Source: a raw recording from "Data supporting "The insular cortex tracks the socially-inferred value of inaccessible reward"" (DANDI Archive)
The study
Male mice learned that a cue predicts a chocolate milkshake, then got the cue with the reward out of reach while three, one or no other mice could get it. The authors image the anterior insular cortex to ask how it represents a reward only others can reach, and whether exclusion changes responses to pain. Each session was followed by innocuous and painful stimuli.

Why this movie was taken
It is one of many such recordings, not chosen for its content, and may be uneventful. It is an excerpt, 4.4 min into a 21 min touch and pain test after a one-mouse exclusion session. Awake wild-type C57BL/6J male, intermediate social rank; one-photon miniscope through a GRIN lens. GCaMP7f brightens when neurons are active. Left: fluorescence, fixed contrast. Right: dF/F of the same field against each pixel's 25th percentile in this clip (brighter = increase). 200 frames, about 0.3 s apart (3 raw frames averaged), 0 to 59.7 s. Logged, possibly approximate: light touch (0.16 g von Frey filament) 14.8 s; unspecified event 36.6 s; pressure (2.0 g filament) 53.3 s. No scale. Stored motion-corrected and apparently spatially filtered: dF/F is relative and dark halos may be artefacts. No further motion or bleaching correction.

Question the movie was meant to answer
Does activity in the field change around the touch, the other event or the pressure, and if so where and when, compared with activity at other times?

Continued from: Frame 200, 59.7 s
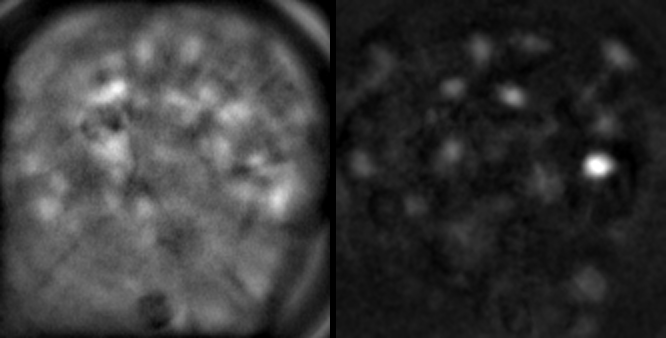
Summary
Insular neurons fire, calcium enters through voltage-gated channels, and GCaMP7f brightens, so each rise dates spiking. The falls here are slow, taking about 5 s to halve in a typical cell, so brightness alone does not show continued firing. A small, changing minority of cells was bright at any moment. Before the touch, activity passed between cells, one of them bright for many seconds through repeated bursts. From 13.2 to 14.1 s, just before the touch entry, at least five cells began rising together, including a marginal neuron that peaked near 18.6 s; others joined until about 24 s. One neuron dominated from 23.7 s while many faded, but recruitment continued. A group beside the dark gaps rose around the unspecified event (36.0 to 39 s), seven or more sites started together near 41 to 42 s, and starts became rare by 48 to 52 s. A few cells brightened around the pressure, and scattered recruitment followed by 59.7 s. In other work, anterior insular neurons respond to social contact (PMC7529241) and the insula is tied to pain and bodily state (PMC10352765); this turnover could reflect arousal or movement, neither measured here.

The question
The movie answers this only partly. Activity changes around all three entries, but no response is consistent or field-wide. For touch, the main group, the marginal neuron included, started 0.7 to 1.6 s before the entry; only a few cells began after it. For the unspecified event, three cells led by 0.6 to 1.5 s, then two neurons began about 0.6 s after it. For pressure, a mid-field neuron led by about 3.5 s; the best-timed rise, over the vessel-like line, turned upward within 0.5 s. That site also stepped up near 32, 35.4 and 41 s. Starts in the 2 s after each entry were no more frequent than in many other windows; the densest 2 s came near 41 to 42 s, with no entry. Another mouse given the same touch likewise showed more rising sites before its entry than after. Approach, handling, late logging or chance could explain such leads. One trial each cannot establish evoked responses.

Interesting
First, calcium signals last far longer than the indicator should need. Cells fell nearly exponentially with half-times mostly of 3 to 11 s, and two other recordings, one from another mouse, gave similar values, whereas jGCaMP7f decays in about 0.1 s in nerve terminals (PMC12045362). Slow clearance in strongly expressing somata, or processing of the stored movie, seems likelier than firing that tapers alike in every cell. I am confident of the duration, not the cause. Paired spike recording and unprocessed frames would test it.

Second, nearby cells take turns: beside the dark gaps, the upper neuron peaked near 36.8 s, again near 39.6 s and again near 42.9 s, while the lower peaked near 40.5 s. This could reflect local inhibition or merely independent inputs. Confidence is good for separate cells, low for interaction. Source extraction, shuffled correlations across the session and interneuron silencing would help.

Third, neurons crowd around the dark gaps and the vessel-like line. Signals there rise abruptly and fall slowly like those elsewhere, while the gaps and line ends stay in place, so most are probably real somata. Several black patches were cells silent against a baseline set by their own long activity, and one beside a bright marginal neuron mirrored it as a filter halo would. I am fairly confident of this. A calcium-independent fluorophore and vascular dye would settle it.

